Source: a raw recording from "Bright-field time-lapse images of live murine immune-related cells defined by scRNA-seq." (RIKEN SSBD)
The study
Single live mouse cells were filmed in bright field (Nikon Ti2-E, inverted, 20x objective), then isolated by an automated cell picker and profiled by single-cell RNA sequencing, which assigned each cell's type. One set covers three cell lines (T cell, leukemia, hematopoietic progenitor), the other primary blood mononuclear cells.

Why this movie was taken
It is one of many recordings pairing a cell's appearance over time with its sequenced type; it was not chosen for any event and may be uneventful. This cell was assigned to the leukemia line; the lines were imaged as a mixture (inferred from the file name). No treatment, stimulus or control is recorded; medium, temperature and substrate are unknown. There is one greyscale panel and one focal plane, with no fluorescent marker: brightness is optical contrast and depends on focus. There are 30 frames, 1 min apart, 0 to 29 min. The field is 32 x 32 µm, enlarged 4x from 100 x 100 px (0.08 µm per pixel as shown), with fixed contrast and no frames dropped or averaged. The crop appears re-centred on the cell in each frame (inferred), so travel across the dish cannot be read.

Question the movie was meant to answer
What do the shape, outline and internal texture of this cell look like, and do they change over 29 min?

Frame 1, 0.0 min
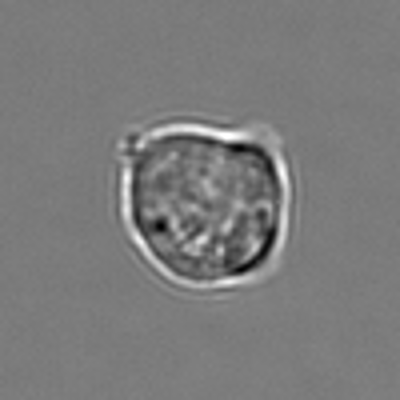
This is a single mouse leukemia-line cell, a blood-lineage cell that need not spread on a surface but that, like other leukocytes, may be able to polarise into a front and a rear. Its shape depends on a thin actomyosin cortex under the plasma membrane, which pulls the cell round against internal pressure. Where the cortex weakens or detaches, the membrane can bulge as a bleb; where actin polymerises, it can push out a ruffle or lamella. Leukemic blasts typically have a large nucleus and scant cytoplasm. The recording asks how steady this outline and interior are over 29 min in a cell whose identity was then read from its RNA.

At the start the cell is intact and probably viable, about 12–13 µm across, with a sharp, largely continuous margin and no division furrow. Its cortex is not uniformly rounded: the outline is slightly angular, with two low, pale bulges at neighbouring corners, probably thin blebs or ruffles poor in organelles, and a small knob at another corner that could be a microvillus-like tip, a tiny bleb or attached debris. The interior is polarised: coarse granules, including one compact dense body, gather in one half, probably organelle-rich cytoplasm, while the smoother half probably holds the nucleus, although no nuclear envelope is resolved.

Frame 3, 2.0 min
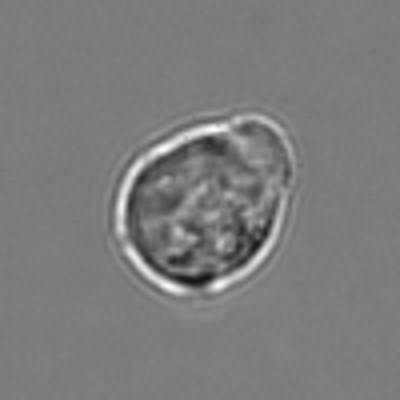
The cell's cortex is actively remodelling, and the site of protrusion shifts within minutes. The small knob first grows into a cluster of blurred protrusions at 1 min. By 2 min it is gone, leaving that side smooth, so fixed debris is now less likely than blebs or ruffles that retracted, although loose material drifting away or rolling of the cell could look similar.

At the neighbouring corner, already rounding outward at 1 min, the cell has by 2 min a broad dome about 7 µm wide at its base. Its thin rim, sharp shoulders and granule-poor contents suggest a bleb: cortical tension probably drives cytosol outward where the membrane is weakly held, while larger organelles lag behind. The cell is now oval, about 15 by 13 µm. A faint bulge lies near the opposite pole, but polarity or migration cannot be inferred. Granules have also rearranged and the compact dense body is no longer identifiable, through internal movement, rolling or a focus change.

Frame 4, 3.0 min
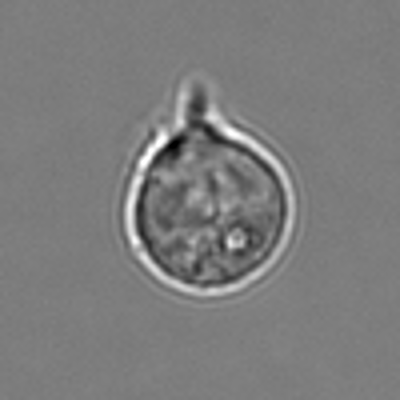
Within a minute the cell has taken back its broad dome and rounded up, while a narrow protrusion has appeared elsewhere on the margin. Bleb retraction fits this speed: in other cells, actin and myosin reassemble under a bleb's membrane and pull it in within a minute or two. The body is now nearly circular, about 13 µm across, and its margin is smooth where the dome stood.

The new protrusion, about 3.5 µm long and 2 µm wide, rises from sloping shoulders with dark material at its base. That drawn-out shape is less typical of a pressure-driven bleb and may be an actin-supported or uropod-like projection, but a dome narrowed and turned by partial rotation remains possible. Its blurred tip probably lies out of focus.

Inside, a bright round body about 1.5 µm wide, probably a vacuole or lipid droplet, sits near a fainter one seen at 2 min. If it is the same body, wholesale rolling is less likely and a focus shift may explain its sharpening.

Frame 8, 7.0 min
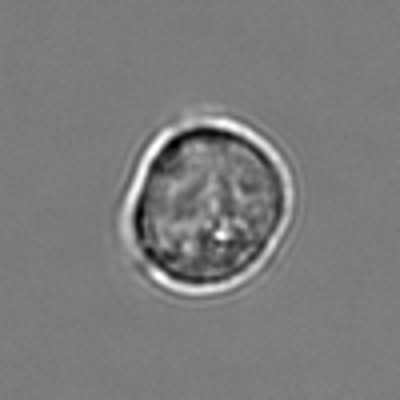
The cell keeps remodelling its cortex, making and withdrawing several protrusions in four minutes before rounding up again. The narrow protrusion becomes a short, pale cone at 4 min and is gone by 5 min, so a stable uropod now looks unlikely. By then small projections have emerged about a quarter of the circumference away. At 6 min the cell carries a broad lobe and a separate small knob, with an indented flank between them; by 7 min all are largely gone and the body is a smooth, slightly angular round about 13 µm across.

The bright round body stays in nearly the same part of the cell throughout, so wholesale rolling cannot easily explain the shifting protrusions. Its brief change to a darker ring at 6 min probably reflects focus. Internal pressure alone would not indent the flank, so local actomyosin contraction probably contributes, perhaps alongside actin-driven ruffling. Most protrusions arise on the half facing away from this body, hinting at a weak polarity, but migration cannot be judged.

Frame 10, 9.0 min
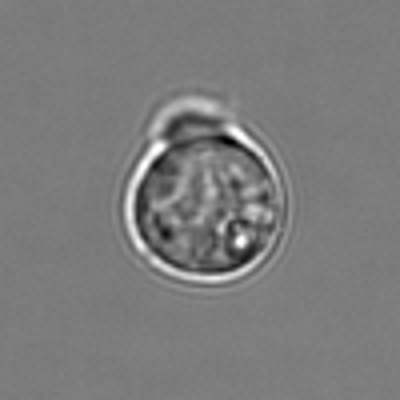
The cell pushes out another large bleb within a minute, while a smaller protrusion is lost elsewhere. At 8 min a faint knob marks one corner and the future bleb site is smooth; by 9 min the knob is gone and a dome about 6 µm wide and 3 µm high stands roughly a third of the circumference away. The dome is smooth and lacks coarse granules, and a dark boundary continues the body's curve across its base. That boundary may be cortex left behind as the membrane detached, although the edge of the nucleus or organelle-rich interior, or dome and body overlapping at different heights, could look similar.

The rest of the cell rounds up and looks slightly smaller, as expected if contraction squeezed cytosol into the bleb, but focus also affects apparent size. The bright body shifts by only 1–2 µm, and a dense body near the former knob stays put, so rolling is an unlikely explanation. The dome again faces away from the bright body, modestly supporting the suggested polarity.

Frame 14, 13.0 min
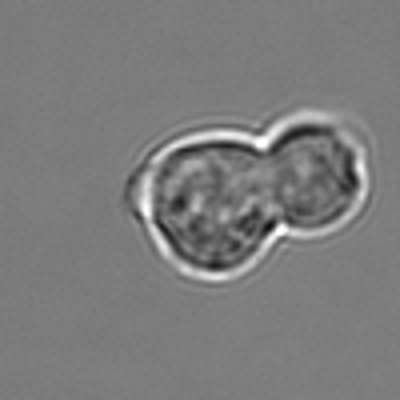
The cell has switched from small, brief domes to driving much of its contents into one large lobe. The 9 min bleb is gone by 10 min. The margin about a quarter-turn away then looks ragged, fades by 11 min, and carries a blurred protrusion at 12 min. By 13 min this is a rounded lobe about 8 µm across, joined by a neck about 7 µm wide. The main body narrows to about 11 µm, so contraction probably squeezed cytoplasm through a weakened patch of cortex, with stiffer cortex perhaps holding the neck.

The other side of the cell is active at the same time: a ragged fringe at 11 min becomes a beaded knob at 12 min, and a small cap bulges on that side, opposite the lobe, at 13 min. The cortex therefore yielded in two places, but only one took the bulk of the contents.

Unlike the earlier domes, the lobe is granular, so organelles probably entered too; whether the nucleus did is unclear. Unequal halves without prior division signs make cytokinesis unlikely, and the continuous interior argues against a second cell.

The dense body stays within about 1 µm, opposing wholesale rolling. The lobe arose nearer the bright body's side, so the active part of the margin has moved from where it was before 10 min; that body is no longer identifiable.

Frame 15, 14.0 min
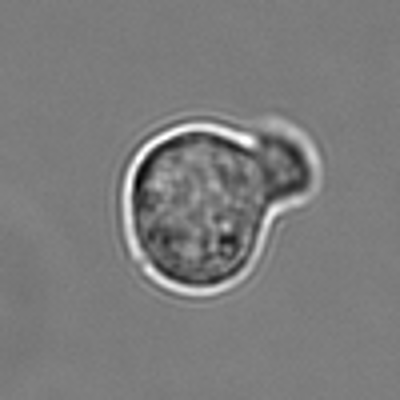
The cell has pulled most of the large lobe back within a minute, so that extrusion was reversible. The lobe shrinks from about 8 µm across to a hooked remnant projecting about 4 µm, while the main body swells from about 11 µm to roughly 11 by 14 µm. Cytoplasm therefore probably flowed back through the neck, as cortex rebuilt beneath the lobe's membrane and contracted. This return further weakens cytokinesis or a second cell as explanations. The neck did not pinch shut, although a faint boundary now follows the body's curve across the remnant's base, perhaps cortex or simply overlap at different heights.

The pale cap at the opposite pole is also gone, leaving that margin smooth. The remnant's outer rim is blurred, so part of it probably lies out of focus. Inside, a compact dense body now sits beside a small bright one on the remnant's side, and the dense body's earlier position is empty. Internal flow could explain this, but the earlier argument against rolling no longer holds for this minute.

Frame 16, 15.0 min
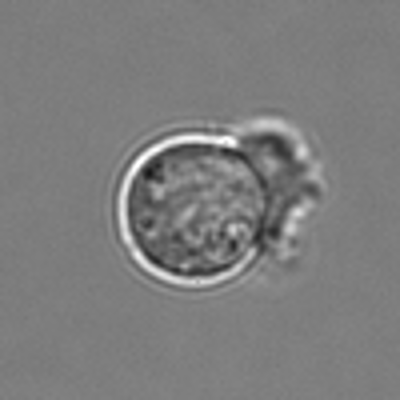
Instead of finishing its retraction, the cell turns the hooked remnant into a broad, ragged collar of membrane, while the rest of the body rounds up. The collar now follows about 10 µm of the margin and still projects 4–5 µm, with a scalloped, blurred edge. This looks less like one pressure-driven bleb than like membrane crumpling as cortex contracts beneath it, actin-driven ruffling, or several small blebs side by side; part of it probably lies out of focus.

The main body shortens from about 14 to 12 µm and becomes nearly circular, so contraction may have pushed some cytoplasm back into the collar. The dark boundary across its base is now sharper and continues the body's curve, which favours a cortex-like boundary over simple overlap, without proving it.

The paired dense and bright bodies stay close to their 14 min positions, making large rolling unlikely this minute. Another dense body sharpens on the opposite side, through movement or focus. The smooth, intact body gives no clear sign of fragmentation or death.

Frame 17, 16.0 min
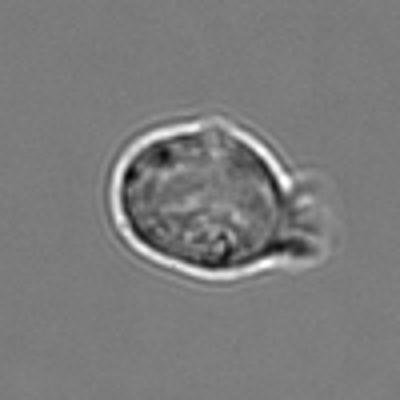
The cell is drawing in the ragged collar while the main body relaxes outward from its rounded shape. The collar's base shortens from about 10 to 7 µm and it still projects 3–4 µm, but it is now a faint skirt with fine ridges running outward from the body. As cytoplasm drains back, spare membrane probably gathers into folds, although retraction fibres or actin-supported ruffles could look similar, and part of it lies out of focus. The body widens from about 12 to 14 µm, as expected if volume returned and squeezing eased. The flank running into the skirt is slightly concave, suggesting local tension.

About a quarter-turn away, the cell forms a new pointed corner with a pale gap in its rim, perhaps a small bleb or ruffle starting.

The skirt, the paired dense and bright bodies and the opposite dense granules all shift the same way around the cell, by roughly 10–25°. Modest rotation therefore probably contributes, and some of the collar's apparent change in place is not remodelling.

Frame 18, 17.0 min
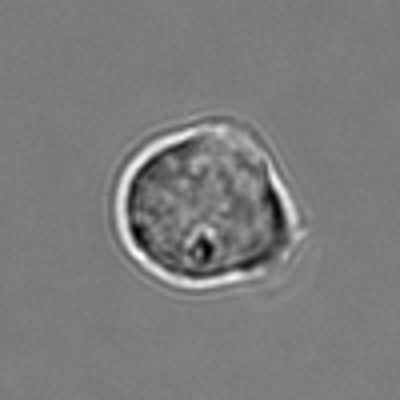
The cell has nearly finished drawing in its collar, while the weak patch a quarter-turn away has broadened. The skirt, which projected 3–4 µm, is now a faint fringe with a small spike at a blunt corner. Its membrane has probably folded back onto a rebuilt, contracting cortex, although some may lie out of focus. The flank leading to this corner is straight and drawn in, suggesting tension that persists during retraction.

The pointed corner seen at 16 min has become a low, blurred, pale cap about 6 µm wide, with granular texture reaching close to its edge. This supports a starting bleb or ruffle there, but there is no separate dome yet, and a tilted or defocused margin could look similar.

The paired dense and bright bodies and the collar remnant again shift the same way, by roughly 15–30°, so modest rotation probably continues. The two dense granules opposite are no longer identifiable, and the dark patch now on that side does not fit the same turn, so tilt, focus or internal movement also contributes.

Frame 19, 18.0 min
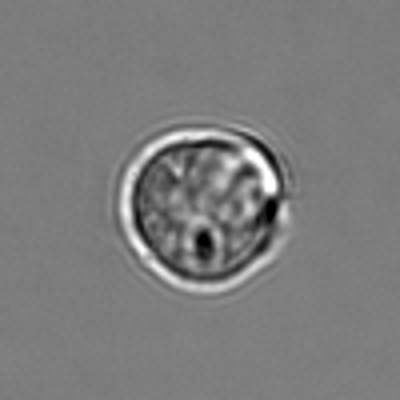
The cell has rounded up, withdrawing the low cap and nearly all of its collar. The body goes from about 15 by 13.5 µm to nearly circular at about 12–13 µm. Cortex has probably re-formed under both patches and now pulls fairly evenly around the cell. The cap therefore never grew into a full dome.

Remodelling is probably not finished. From the near edge of the former cap along the flank towards the old corner, the margin carries a sharp arc about 4–5 µm long with reversed contrast; the far part of the cap's site already has an ordinary rim. The arc ends near a very dark spot and a small pale bump, which sit where the collar's spike stood at 17 min, so folded membrane from the collar may still be gathered there. The arc could be a membrane fold or shallow bleb above or below the focal plane, so a protrusion pointing along the line of sight cannot be excluded.

The dense body moves by only about 0.5 µm, so the recent rotation has probably paused. Its bright partner is no longer distinct, and the interior looks coarser, through focus or organelle rearrangement.

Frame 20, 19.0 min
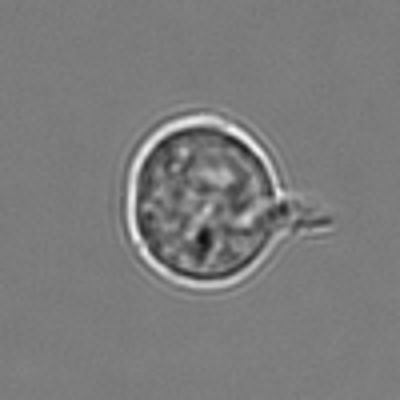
The cell has put out a narrow, tapering projection just where the very dark spot and pale bump marked the margin at 18 min, so that patch was still being remodelled. The projection extends about 4 µm, narrows from a base about 3 µm wide, and carries streaks along its length rather than a rounded dome. This suggests folded membrane drawn into a tail, or an actin-supported or uropod-like extension, more than a freshly inflated bleb. Dark granules at its base may be organelles entering it, and the straight flank on one side suggests tension toward it.

The neighbouring reversed-contrast arc has given way to an ordinary smooth margin. A fold or protrusion may therefore have lain outside the focal plane and swung into view, so new outgrowth is not certain.

The dense body stays in place, arguing against large in-plane rotation but not a slight tilt. The body is now about 14 by 12 µm and remains intact.

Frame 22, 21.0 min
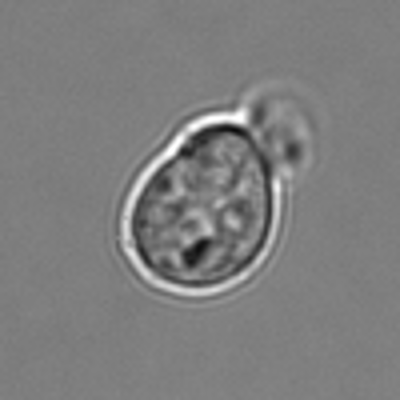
The cell withdraws one protrusion and builds a larger one elsewhere, so the weak site in its cortex has moved again, although it stays within the half of the margin that has produced nearly every sizeable protrusion since 12 min. By 20 min the narrow tail is gone, leaving at most a faint corner, which argues against a stable uropod. The body has become egg-shaped, about 16 by 12 µm, tapering to a new knob nearly a quarter of the circumference away.

By 21 min a blurred lobe about 6–7 µm wide stands near the knob's site. Contraction probably drove cytoplasm out there, and dark granules suggest organelles entered. A dark, continuous boundary across its base could be persisting or rebuilt cortex, or overlap, since the lobe lies out of focus. A shallow waist beside it suggests local tension.

The dense body stays near the opposite pole, so large in-plane rotation is unlikely, although it turns obliquely, perhaps through slight tilt or internal flow. The main body remains intact.

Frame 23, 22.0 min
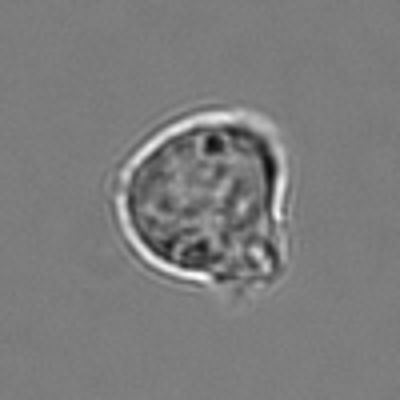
The cell takes back its blurred lobe within a minute while its cortex gives way about a quarter of the circumference away. Where the lobe stood, only a thickened, pale rim over a dark band remains, probably membrane folding onto rebuilt cortex. The waist beside it has smoothed out, as expected if local tension eased and cytoplasm returned. A compact dense body now lies just under the margin near the lobe's former base; it could be an organelle carried back, but a focus change could also reveal it.

At the new site, the cell forms a blunt corner where about 7 µm of margin loses its sharp rim and faint wisps project outward. A bright body ringed by dark material sits inside, so organelles, or a small out-of-plane bleb, may occupy this corner. The straight flank leading to it suggests tension.

The central bright body moves only about 1 µm and dark granules persist near the old dense body's position, so rotation of the lobe is a less likely explanation than retraction and fresh remodelling.

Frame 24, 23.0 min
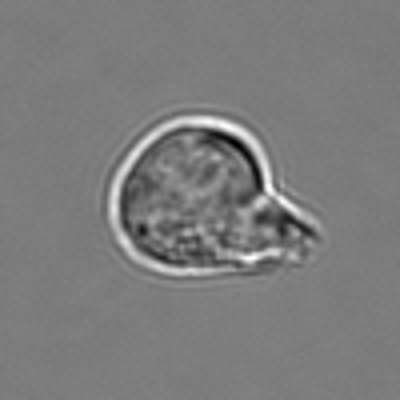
The weak corner has become a large tapering projection within a minute, while the rest of the cell has contracted into a smooth, nearly circular body about 13 µm across. Contraction probably drove cytoplasm through the softened cortex, and dark granules within the projection suggest organelles went with it. The projection reaches about 5 µm beyond the body from a base about 6–7 µm wide. Its straight edges and ragged tip resemble the 19 min tail more than a domed bleb, so tension, actin support or folded membrane may shape it. A sharp notch on one side suggests local constriction, while the opposite flank runs straight into the body; the bright streak inside that flank could be a fold or overlap at another height.

The thickened rim at the former lobe is smooth, consistent with completed retraction. The projection points roughly 25–30° from the earlier corner, but the internal granules show no matching turn, so simple in-plane rotation cannot explain the change. The dense body under the margin is no longer identifiable, through movement, tilt or focus.

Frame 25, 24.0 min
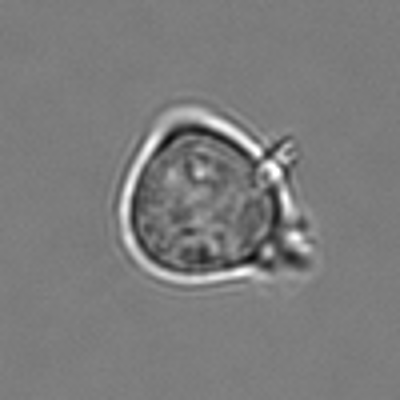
The cell takes back most of its tapering projection within a minute, leaving two small remnants at the edges of its former base. Near the old notch, a forked spike about 2 µm long rises beside a bright, ring-like body about 1.5 µm across, perhaps a small bleb or folded membrane. Near the other edge, a blurred cluster of knobs still projects about 3 µm. Between them the margin is a smooth rim over a dark boundary, so cortex has probably re-formed across the base and contracted, gathering excess membrane at the ends. The tail again proves short-lived, although part may have tilted out of focus.

Elsewhere, the cell has pushed its once-round margin into a broad, blunt corner with a thickened, pale rim and straight flanks. This could be early cortical weakening, or tilt or defocus, since no separate bleb is visible. Dark granules persist in the half opposite this corner, giving no clear sign of large in-plane rotation, and the body remains intact.

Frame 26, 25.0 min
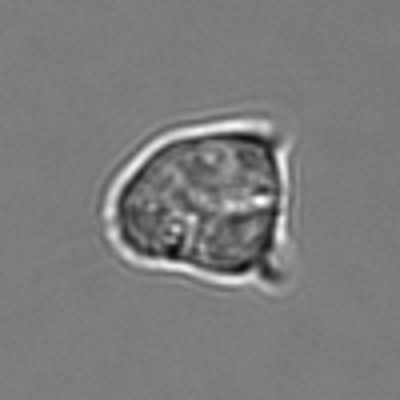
The cell has almost finished drawing in its tapering projection, and its tension now flattens that side instead of rounding it. The forked spike with its ring-like body is reduced to a faint corner, and the knobbed cluster to a dark spike about 2 µm long. Between them the margin is nearly straight for about 8 µm. Cortex has probably rebuilt there and is pulled taut; the corners sit farther apart than the remnants did.

The blunt corner of 24 min has flattened without forming a bleb, so it was not a lasting weak site. The cell instead elongates to about 14 by 13 µm, bulging opposite the flat side. A neighbouring flank is shallowly indented beside a dense body, probably through local contraction.

Inside, a bright streak 3–4 µm long runs inward from the flat margin, and a short rod-like one lies near the indentation. These could be membrane folds above or below focus, or rearranged organelles. The corners shift in opposite senses, so in-plane rotation alone cannot explain the change.

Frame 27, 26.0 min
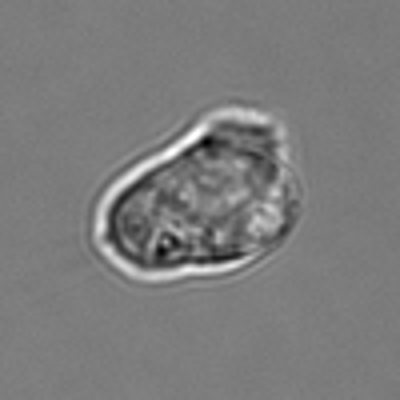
The cell gives up its taut, flat side within a minute and elongates to about 16–17 by 10–11 µm, pushing material toward that end. The flat margin now bulges as a low, faint-rimmed dome, probably a shallow bleb partly out of focus, so any cortex rebuilt there at 25 min soon yielded. The dark spike at one corner is gone. At the other corner, the cell raises a ragged cap about 6 µm wide and 2–3 µm high. A dark boundary across its base may be cortex, or overlap at another height.

The cell now looks front–rear polarised: both bulges lie at the broad end, while the opposite end is narrow and smooth, with granules nearby. Very faint lines, hinted at 25 min, run outward from the narrow end and could be retraction fibres, as at the rear of a leukocyte. The long flank beside the cap changes from convex to slightly concave, so contraction there probably drives cytoplasm into both bulges.

The inward bright streak has given way to a coarse bright patch behind the dome, perhaps organelles or folded membrane. The dense body shifts only about 1 µm, arguing against large in-plane rotation. The rod-like streak now appears on the dense body's other side, so slight tilt or internal movement probably contributes.

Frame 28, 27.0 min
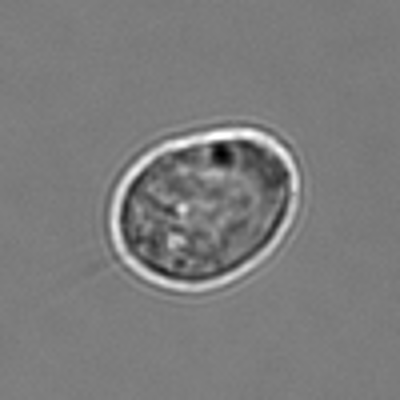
The cell has withdrawn both bulges within a minute and relaxed into a smooth oval about 15 by 12–13 µm. The concave flank beside the ragged cap is now straight to gently convex, and the shallow indentation opposite has filled out. Local contraction therefore probably eased as cytoplasm returned from the cap and dome, while rebuilt cortex restored a sharp rim around the whole cell.

The thin line outside the opposite end has become clear. It runs about 8 µm straight out from the margin, in the direction already hinted at 25–26 min, so it is probably a retraction fibre or tether at the cell's rear rather than background texture. That end is the one facing away from the recent protrusions.

Just under the margin near the cap's former base, a very dense body about 1.5 µm wide now stands out; it could be an organelle carried back, a compact membrane fold, or the dark spot already there, sharpened by focus. The coarse bright patch behind the dome has given way to smoother contents, so it may have been folded membrane rather than stable organelles. The central bright spot moves only about 1 µm, arguing against large rotation.

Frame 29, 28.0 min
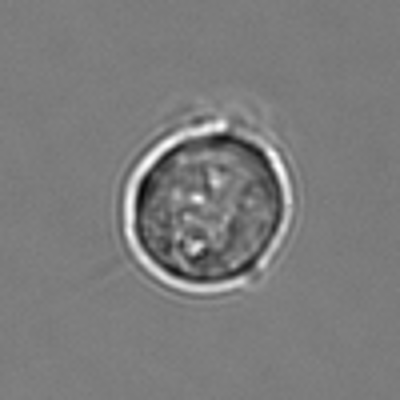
The cell contracts from a 15 µm oval into a nearly circular body about 13 µm across, while its margin loosens again where the ragged cap stood at 26 min. A very faint, pale fringe now projects about 3 µm there over a width of 7–8 µm, and the sharp rim beneath it is broken and stepped. Contraction probably pushed a little cytosol through this recently repaired patch, making a thin bleb or ruffle mostly out of focus, so the continuous rim seen at 27 min was short-lived. A dark boundary still follows the body's curve under the fringe and may be cortex.

The very dense body under that margin is no longer distinct; it may have moved, merged with the boundary or left focus. More than a third of the way round from the fringe, the rim has a second, narrow gap with a bump about 1 µm wide, perhaps a tiny bleb.

The two main bright bodies both move 1–1.5 µm away from the neighbouring end as that end shortens, which fits contraction better than large rotation. The thin line outside that end stays clear and points the same way, so a fibre or tether at the rear is now the better reading, and the cell has not turned much in the plane.

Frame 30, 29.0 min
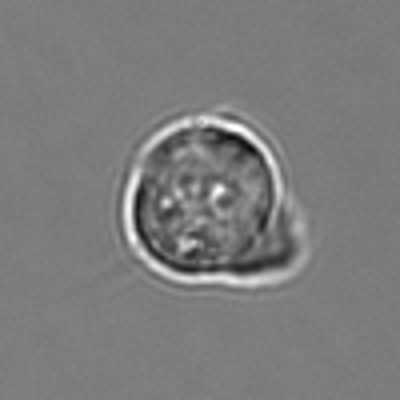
The cell inflates a new bleb just where the narrow rim gap and 1 µm bump appeared at 28 min, so that bump was probably an early break in the cortex or its membrane attachment. Within a minute a smooth bulge about 7–8 µm wide at its base projects 3–4 µm. It contains few coarse granules, suggesting mainly cytosol was driven out. A dark boundary continues the body's curve across its base, but in broken pieces, as expected if detached cortex is being left behind and dismantled; overlap at different heights remains possible.

The faint fringe elsewhere has nearly gone and the rim there is almost continuous, so cortex probably re-formed. The lower bright body barely moves and the line at the rear still points the same way, opposing large in-plane rotation, although the central bright spots rearrange through flow or focus.

Over 29 min this cell repeatedly makes and withdraws blebs and folds, without division or clear fragmentation. The sites shift, but not at random: before 10 min most protrusions face away from the granule-rich part; from 12 min nearly all sizeable ones arise in one half, about 100° from the earlier direction, with the fibre-like line roughly opposite. This fits a weak front–rear polarity that reoriented once, although a fixed contact with the dish could do the same. Migration and the cause of the activity cannot be read from the movie.

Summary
This leukemia-line cell's shape probably reflects a balance between its contractile actomyosin cortex and internal pressure. Where the cortex weakens or detaches, cytoplasm bulges out; as it rebuilds and contracts, the bulge returns. Starting 12–13 µm across with low bulges and a knob, the cell raised a broad dome by 2 min and withdrew it by 3 min. Small protrusions came and went until 7 min, and another dome rose at 9 min, most of them facing away from the granule-rich part of the cell. At 13 min it drove granular cytoplasm into an 8 µm lobe, recovered most of it by 14 min, then formed a ragged collar (15 min) that shrank until it rounded up at 18 min. Short-lived tails followed at 19 and 23 min, with a blurred lobe between them at 21 min. It withdrew the second tail unevenly (24–25 min), raised two bulges at 26 min, lost them by 27 min, and was blebbing again at 29 min. From 12 min nearly every sizeable protrusion arose in one half of the margin, and a thin line, probably a fibre at the rear, became clear on the other side at 27–29 min. The body stayed intact, with no completed division.

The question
The movie answers this partly: clearly for outline, weakly for texture. The cell alternates between a nearly circular body about 12–13 µm across (3, 18 min) and ovals, lobes or tails, often changing within a minute (2–3, 13–14, 22–24, 28–29 min). Its margin is mostly sharp, but protrusions are smooth, ragged or granular. The interior is coarse, with granules gathered in one part early on and dense and bright bodies that move or disappear; one focal plane cannot separate organelle movement from tilt or defocus, and no nucleus is resolved. One-minute sampling misses how protrusions start. Three other recorded cells of this line also remodel constantly but are more elongated, with a lasting knob or granular end, in two of them trailing a thin fibre; this cell looks like a rounder, less polarised version, though four cells cannot define the line.

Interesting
1. The cell reversibly extrudes granular cytoplasm (13–14 min). Its cortex may tolerate large ruptures, as in blebbing amoeboid cells, but stress or early apoptosis could also cause blebbing. I am confident of the reversal, not the cause. Test with myosin inhibition, a caspase reporter and annexin V, and a nuclear dye to see whether the nucleus enters.

2. A dark boundary often crosses protrusion bases (9, 15, 21, 29 min), broken at 29 min. It could be cortex left behind and dismantled, as described for blebs in which a new cortex forms under the membrane while the old one is degraded [PMC12699424]; confidence is low to moderate because overlap looks similar. Image LifeAct and a membrane marker in 3D every few seconds.

3. Protrusion sites are biased rather than scattered. Before 10 min most oppose the granules; from 12 min, including the largest at 13, 23 and 29 min, nearly all lie in one half, roughly opposite the fibre-like line. This suggests a weak front–rear polarity that reoriented around 10–12 min; T cells unable to form a stable uropod also move by blebbing, with blebs recurring in one region [PMC2808253]. A fixed contact with the dish or a local cue could bias the sites instead. Confidence is moderate for the bias and low for its cause, because travel is removed by re-centring. Track uncropped cells with an ezrin reporter and a uropod marker, with and without adhesion.

